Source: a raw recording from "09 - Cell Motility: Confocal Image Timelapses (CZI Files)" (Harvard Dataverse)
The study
Live cells with a constitutive red reporter were imaged hourly in hydrogels (3D culture inferred) in three conditions: Control, Stiff and CondMed (inferred: untreated, gel stiffening, conditioned medium). Species, cell type, gel composition, hour 0, and treatment timing and dose are not stated.

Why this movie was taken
It is one of many recordings made for cell tracking, with three gels per condition, three fields per gel and four sessions. This is Control, gel 3, field 3. Left, grey: red reporter, maximum projection of 27 planes (nominal step 5.67 µm). Right: the same signal in red over brightfield (middle plane only), used by the authors to track gel drift. Both panels show one 639 µm field, 1.07 µm/pixel, 10x/0.30. Nine frames, 1 h apart, span 8 h, labelled hours 37-45 (file clocks suggest about 2 h later). Drift in xy and focus is uncorrected: shared motion is gel or stage drift, and cells may brighten or fade by moving through the imaged depth. Depth movement is lost in the projection, and the brightest parts saturate. Brightfield also shows objects outside that depth; large round outlines are unidentified.

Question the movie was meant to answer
Do individual cells move or change shape in the control gel over these hours, beyond any motion shared by the whole field?

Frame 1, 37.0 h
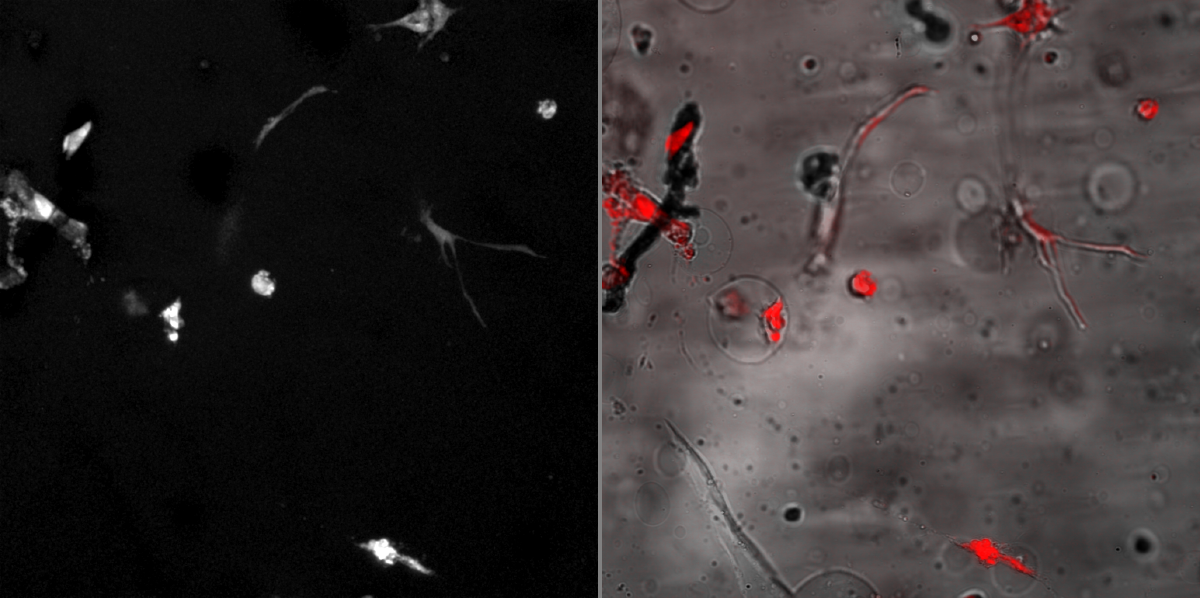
These are living cells, probably embedded in a soft hydrogel, each carrying a constitutive reporter that outlines the cell body and its processes but does not report signalling or adhesion. In other 3D cultures, mesenchymal-type cells move by pushing out actin-driven protrusions, gripping the matrix through integrins where it offers ligands, and pulling the body forward with actomyosin. The surrounding mesh resists, so cells must deform it, degrade it or squeeze through. The hourly series asks whether cells in the control gel do this beyond any drift of the gel itself.

At 37 h the population is already mixed in shape. One cell sends out two slender processes, each roughly 100 µm long, another is drawn into a curved spindle, and a third is stellate, so some cells have had room and traction to spread. Others are compact and about 20 µm across, which could mean confinement, poor adhesion, division or decline; one frame cannot separate these. A spread, knobbly group lies against a dark branching structure of unknown nature and may be using it as a support. Two reporter-positive bodies lie within a large round outline, though overlap in depth could explain that. Long processes show past extension, not present movement.

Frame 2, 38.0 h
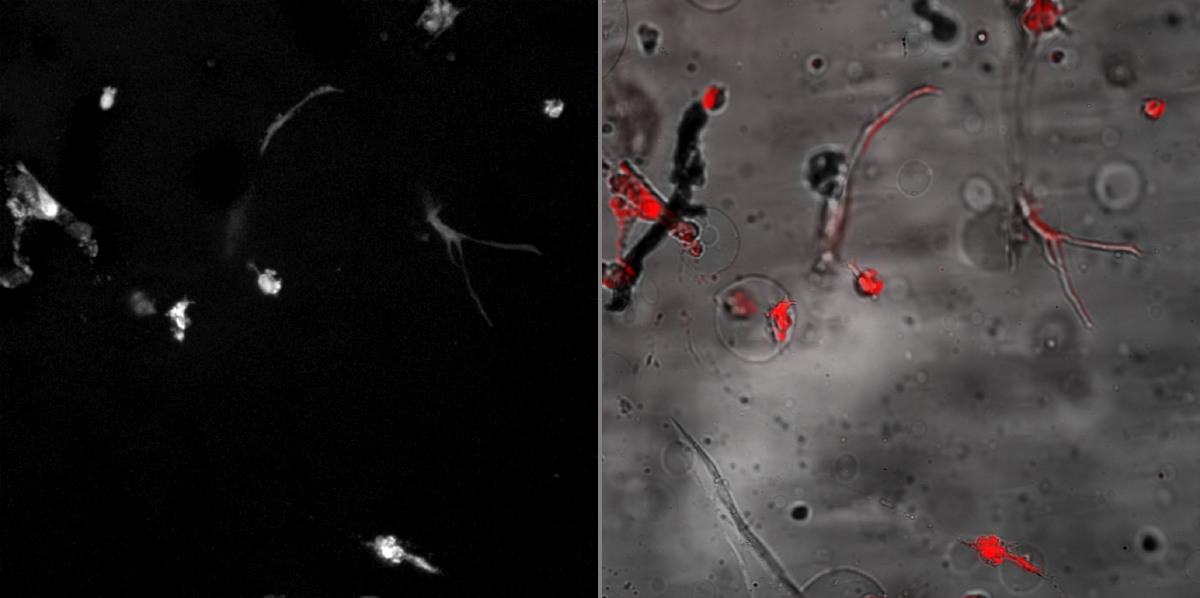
One cell has moved independently of the gel, which shifted everything by only about 7 µm. The elongated cell on the dark structure travelled about 50 µm along it to its far end, if it is the same cell, as its position and the vacated starting point suggest. It also shortened from a spindle to a compact body. That fits a cell pulling in its rear by actomyosin contraction after advancing. In one hydrogel with internal interfaces, cells averaged about 38 µm/h along their main axis, while gel without interfaces allowed little outgrowth (PMC10980809); this cell is probably also following a surface or a gap beside the structure.

The brightest clustered cell has pushed a tapering arm about 35 µm along the group's edge, where no such streak was visible an hour earlier, so it may be using its neighbours as a support. The stellate cell at the field's edge drew in its longest process, roughly 40 µm, probably by releasing adhesions, but keeps shorter points on other sides; some depth shift may add to the change. One compact cell put out a thin process about 15 µm long, so compactness there does not mean inactivity. The curved spindle and the two-process cell barely changed.

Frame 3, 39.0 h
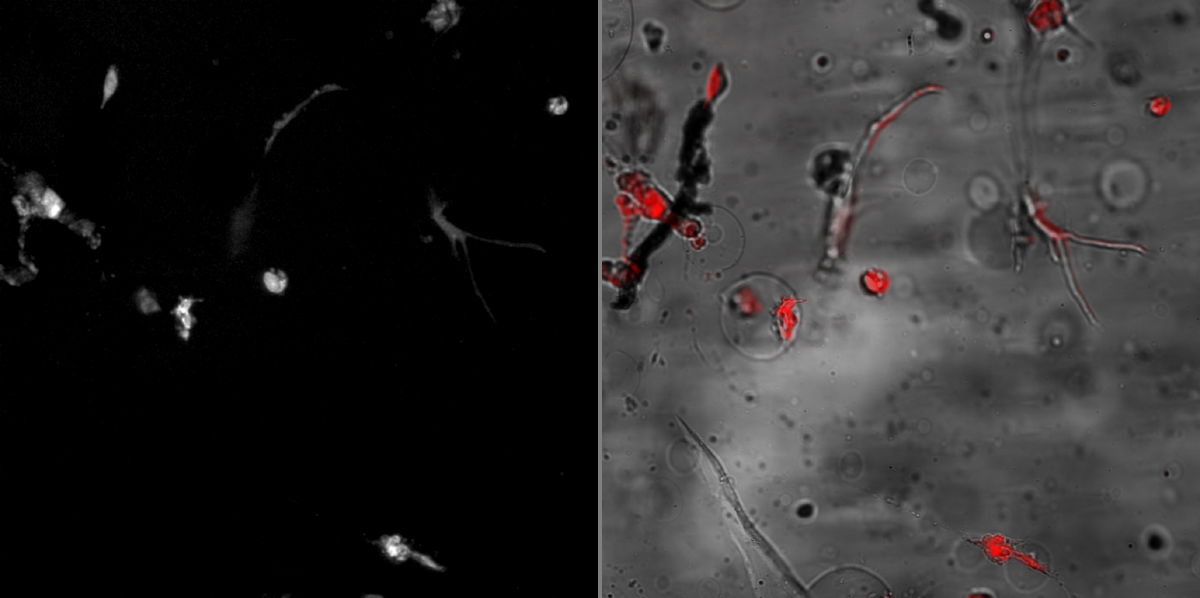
The cell at the end of the dark structure has started another cycle of extension. Its front advanced roughly 20 µm past the structure's visible tip, while a narrow tail stayed near its previous position, so the compact body became a spindle almost twice as long. Gel drift of about 6 µm, shared by its neighbours and mostly across the cell's path, cannot explain this. Alternating shortening and elongation fits protrusion at the front followed by actomyosin-driven rear retraction. The advance also suggests that this cell can extend without lying along the structure, though an out-of-focus extension or a gap could still guide it.

Two other protrusions lasted no more than an hour or so. The compact cell has withdrawn its thin process and is now rounder, without clear displacement. The bright clustered cell has drawn in its roughly 35 µm arm along the group's edge and become blockier. Both probably failed to gain stable traction, although overlap blurs the clustered cell's boundaries. The curved spindle and two-process cell largely hold their shapes, so being elongated here does not by itself mean moving.

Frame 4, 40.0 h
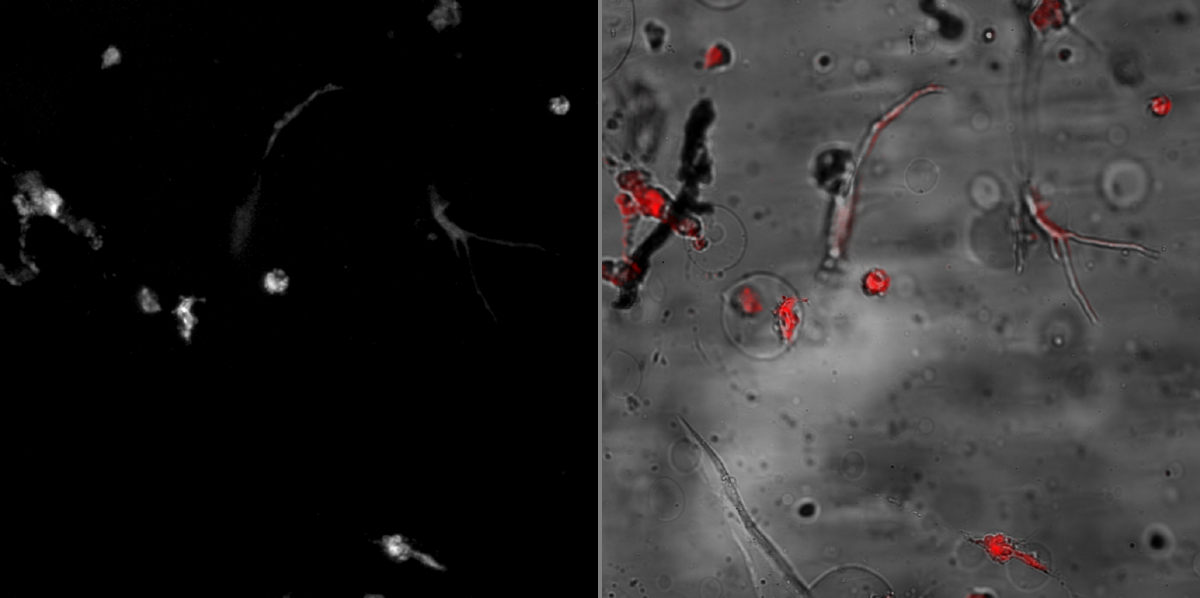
The leading cell has completed the extension-retraction cycle it began last hour. Its centre moved about 30 µm beyond the dark structure while its neighbours shifted only about 2 µm; the front gained roughly 20 µm and the rear about 40 µm, so the spindle became compact again. The narrow tail has shrunk to a short trailing point, as expected if rear adhesions released and actomyosin contraction pulled the body forward. The cell now lies clearly past the structure's visible tip, so continuous contact with that visible part is not needed. At this speed it may still be following a gap, a soft path or an unseen surface.

The round cell below the curved spindle has stayed in place and its surface lobes stand out more. That could be cortical blebbing, driven by contraction, or early decline; but it already had lobes at 37 h, and dimmer, less saturated reporter across the field would make them easier to see. The curved spindle, two-process cell and clustered group largely keep their shapes, so strong migration here remains confined to one visible cell.

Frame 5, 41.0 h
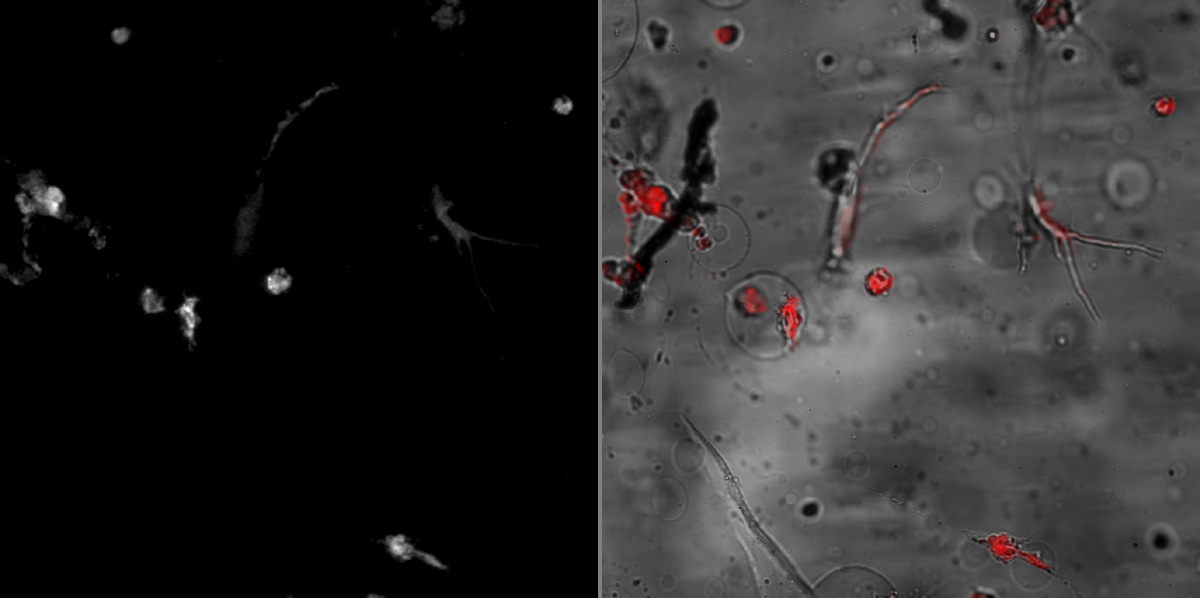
The leading cell has kept going in the same general direction, now about 23 µm farther from the dark structure, while neighbours shared only a 3-4 µm shift. It is smaller and rounder, and the short trailing point seen at 40 h has been taken in, so rear retraction is complete. It may have passed through another extension and contraction between hourly frames, or moved with shorter protrusions; its rounded shape alone does not show amoeboid migration. Persistent travel beyond the structure further supports a soft path, gap or unseen surface.

The clustered cells have withdrawn reporter-filled material from the arm crossing the structure. A rounded lobe there has lost about half of its signal, far more than the slight dimming of compact cells elsewhere, and its outline has shrunk, leaving small beads at the far end. This fits retraction of a cell body or process, although local fragmentation or depth movement is possible. Within the large round outline, the irregular cell has drawn back its thin side process and pushed a narrow, pronged extension about 8 µm from its lower end, with short spikes above. It is shifting its protrusions from one side to another without clear net migration. The curved spindle and two-process cell keep their outlines.

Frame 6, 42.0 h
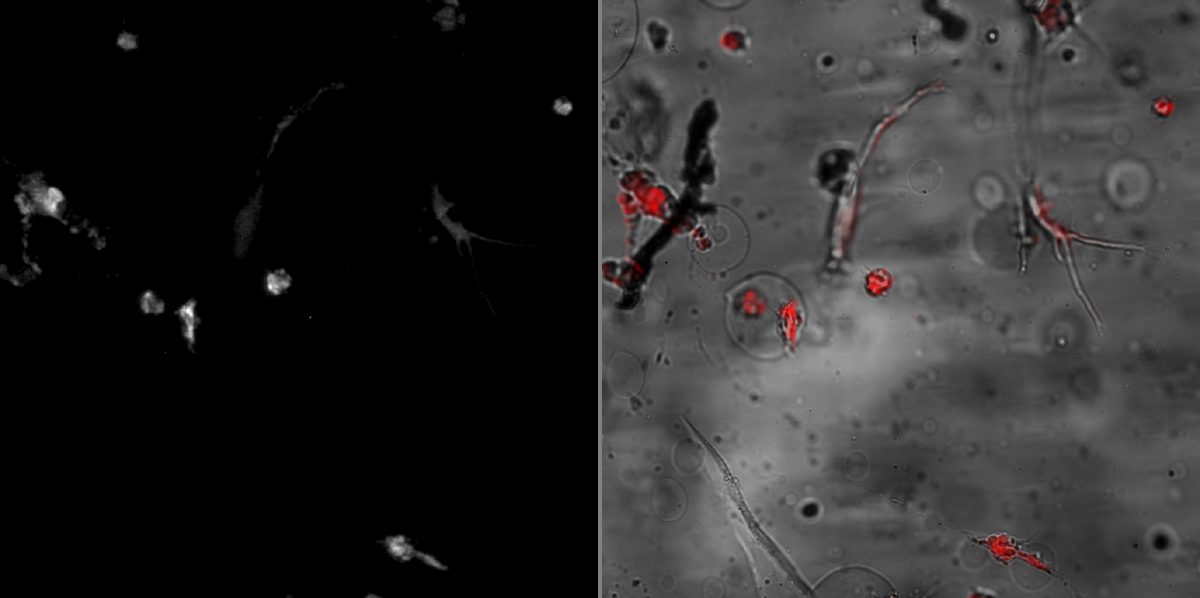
The leading cell has slowed and turned. It shifted only about 9 µm, against roughly 23 µm in the previous hour, while the dark structure and neighbouring cells moved less than 1 µm. The step runs about as much back as sideways, so its directed travel away from the structure has stopped for now. The cell stays compact with no broad front, and a faint fine trace, perhaps a thin process, lies ahead of it. It has probably lost its stable polarity and is repolarising, or has met denser gel or the end of a soft path.

The round cell below the curved spindle now bears fine spikes on one side while staying in place. These are probably filopodia-like protrusions, though retraction fibres could look similar; they make simple decline less likely.

On the clustered cells' arm, the lobe that lost reporter stays dim. A new compact reporter-filled body has appeared at its lower margin, close to a pointed tail of the bright cell. It may be the tip of a process reaching under the dark structure, a fragment, or material from another depth. The two-process cell's side process looks shorter in brightfield and its far part is fading in the projection, so it is either leaving the imaged depth or drawing back.

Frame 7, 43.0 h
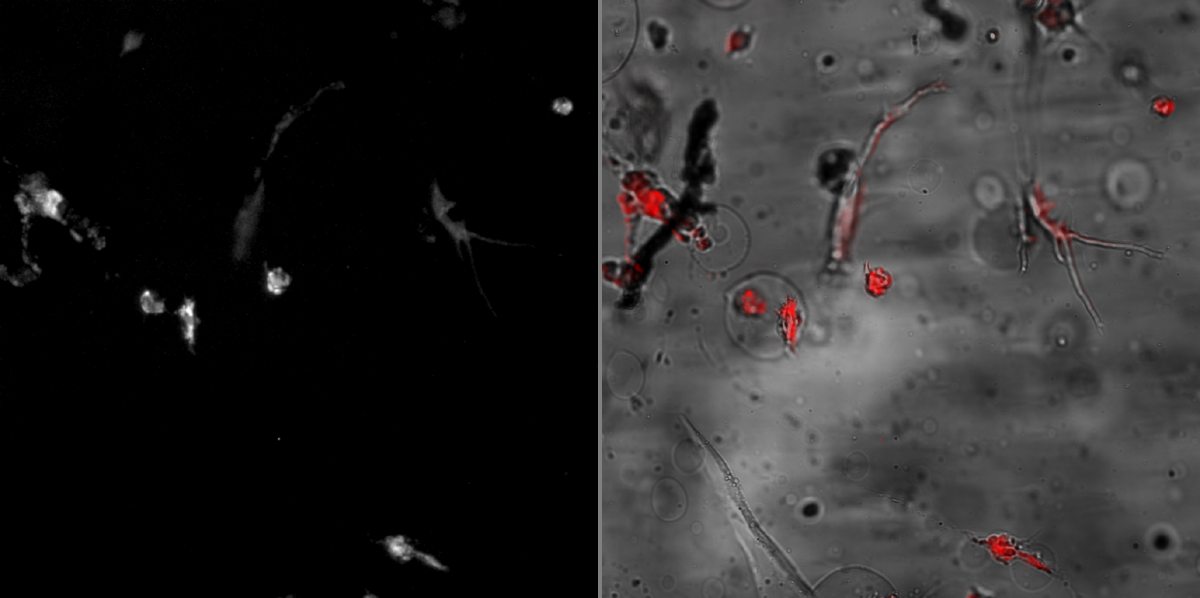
The leading cell is still paused but is changing shape. Its centre shifted only about 5 µm while the gel moved under 1 µm, and a body changing outline can move its own centre by that much, so net migration is doubtful. Its compact body has become wedge-like with pointed ends, probably as actin protrusion sets up a new axis after the turn, but no front can yet be assigned. Its reporter fell by about a quarter while compact cells elsewhere brightened, which suggests movement toward the edge of the imaged depth, or a thinner body.

The round cell below the curved spindle has replaced its short spikes with a single thicker process, roughly 10-15 µm long, on the side where it had extended and withdrawn one at 38-39 h. Its body stays put, so it is probing the same direction again without enough traction to move. This further weakens decline as an explanation; contact with the spindle is not shown.

Under the clustered cells' arm, the new reporter-filled body has lengthened into a rod of about 15-20 µm, so something there is extending even though the group stays put. A very faint thread appears between the two cells inside the large round outline. The two-process cell's side process is long again in brightfield and slightly longer in projection, supporting a focus effect last hour, and a small bud has formed where its processes branch.

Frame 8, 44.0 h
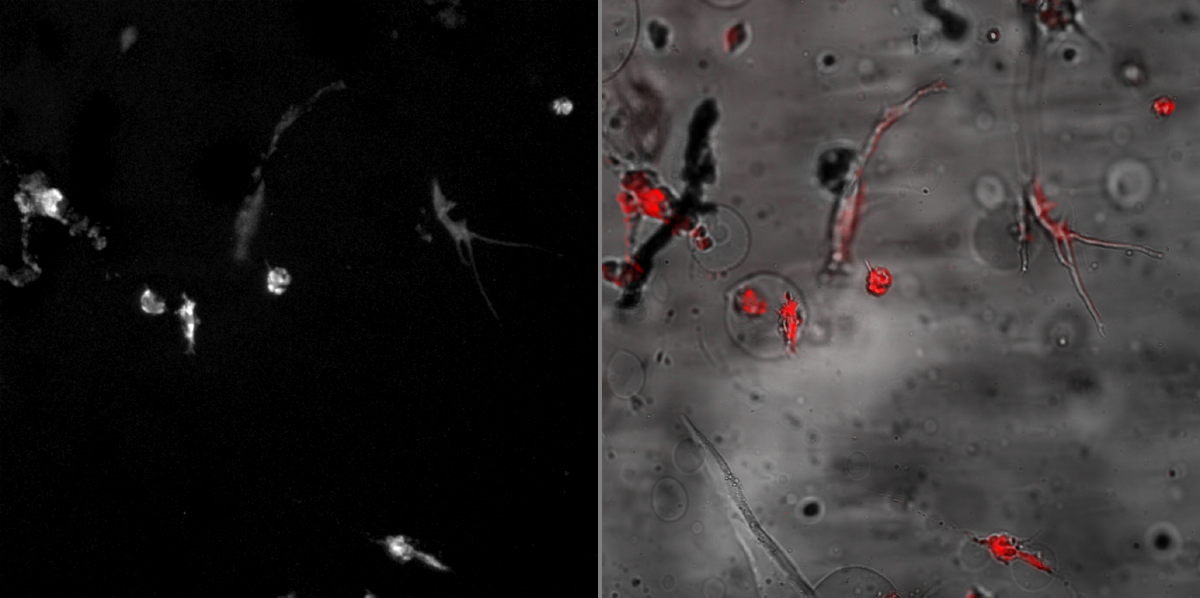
The leading cell remains paused but has reorganised: its lopsided wedge has become a slimmer spindle pointed at both ends. Its centre shifted about 6 µm with the gel almost still, partly back over last hour's ground, so this is a change of shape and balance more than travel. It has probably drawn itself along one axis, but with neither end dominant it still lacks a visible front. Its reporter does not recover as compact cells elsewhere brighten, and the stellate cell fades too while the curved spindle's lower end brightens strongly. A shift in depth is therefore more likely than lower expression.

The round cell below the curved spindle keeps its process in the same direction, now thinner and sharper, while its body stays in place. Persistence for an hour suggests some anchorage, but evidently not enough to pull the body.

Inside the large round outline, the irregular cell has pushed out a short upper point and flared its lower end; its neighbour now shows as a crescent with a pointed top and is brightening, probably as it comes into the imaged depth. Both stay put. The rod under the clustered cells' arm has shrunk to a short knob, through retraction or depth movement. The two-process cell's new bud has sharpened into a short spike. Elsewhere the elongated cells hold their shapes, so most activity is local remodelling.

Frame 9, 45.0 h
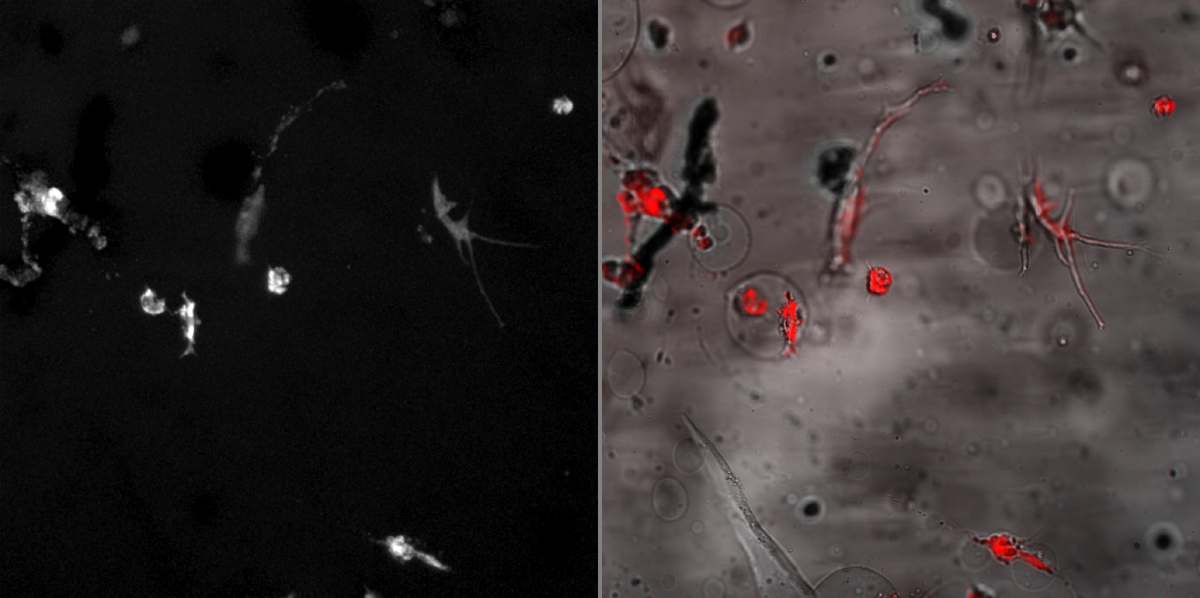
The two-process cell, quiet until now, appears to send out a new process. From the branch point where a bud formed over the last two hours, a thin arm about 40 µm long now curves away, visible in both brightfield and reporter. Actin-driven growth from the bud fits, although part of the arm could have come into focus from another depth. Its body stays put, so it is adding an attachment or probe, not migrating.

The irregular cell inside the large round outline is also spreading in place. Its lower end has widened from about 10 to 17 µm into a forked tip and reached a few micrometres farther, while its upper point persists; opposing pulls may prevent net movement. A thread, only hinted at two hours ago, now spans the gap to its neighbour well above background, probably a filopodium or thin bridge, though overlap in depth could mimic contact.

The round cell below the curved spindle has shortened its process to roughly half, so whatever anchorage it had was temporary. The leading cell remains paused. Reporter in the spindle's upper arm is dimmer and beaded, but its continuous brightfield outline argues against fragmentation.

Over these eight hours, control cells can migrate and reshape beyond gel drift, but only one clearly travelled far; most protrusive activity here was local.

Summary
These reporter-labelled cells, probably embedded in a hydrogel, can move only when protrusion, anchorage and contraction work together. Actin-driven processes must find grip and space before actomyosin can pull the body forward. One cell managed this. From 37 to 41 h it passed along a dark structure and then beyond its tip, about 110 µm net after allowing for drift, if it is the same cell throughout. It alternated between spindle and compact forms, elongating at 39 h and contracting by 40 h. At 42 h it slowed and turned, then changed shape in place until 45 h. Other cells remodelled locally. The stellate cell lost its longest process by 38 h. The bright clustered cell pushed out an arm of about 35 µm at 38 h and withdrew it by 39 h. The round cell below the curved spindle extended a process at 38 h, lost it, and grew another in the same direction at 43 h that was shortening by 45 h. The irregular cell inside the large round outline extended its lower end from 41 h. The curved spindle kept its overall shape and the two-process cell did so until 45 h, when it added a new arm about 40 µm long, so being elongated did not predict migration.

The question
Yes, for some cells, so the movie answers the question partly. Migration is clearest in the frames at 37, 39 and 41 h: one cell outran neighbours that shared a shift of about 19 µm, mostly before 39 h. From 42 h the gel moved less than 1 µm per hour, so the cell's later shifts of 3-6 µm per hour are not drift, but they change direction, accompany shape change and add up to only about 6 µm. Shape change without clear travel shows in the clustered cell at 38-39 h, the round cell at 43-45 h, the irregular cell at 41-45 h and the two-process cell at 45 h. The stellate cell's rounding is less certain because it sits at the field edge and fades, so a depth shift may contribute. The migrating cell fades as well, while the spindle's lower end and the irregular cell's neighbour brighten, which suggests a shared shift in depth. Hourly sampling can miss short cycles, projection hides axial movement, and one field cannot say what fraction of control cells migrates or compare conditions.

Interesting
First, the migrating cell continued roughly in line with the dark structure after leaving its tip, then stopped. A gap or soft path may have guided it, or its polarity may simply have persisted. In one engineered hydrogel, internal interfaces guide rapid 3D migration (PMC10980809). Confidence is moderate for the movement and low for guidance. Faster 3D imaging with fluorescent beads in the gel would show paths and matrix deformation.

Second, a long branching spindle in the lower part of the field is sharp in brightfield but shows no visible reporter from 37 to 45 h. It could be a reporter-silent cell, a fibre or a channel left by a cell. The lack of signal is fairly certain, its identity is not. Nuclear, membrane and matrix stains would distinguish these.

Third, the curved spindle's upper arm grew more beaded in reporter from about 42 h while its brightfield outline stayed continuous. Uneven thinning, vesicle packing or early degeneration are possible. Confidence is low to moderate, since the arm also dimmed by about half while its lower end brightened, so a depth shift could contribute. Higher-resolution membrane imaging with a viability dye would test this.

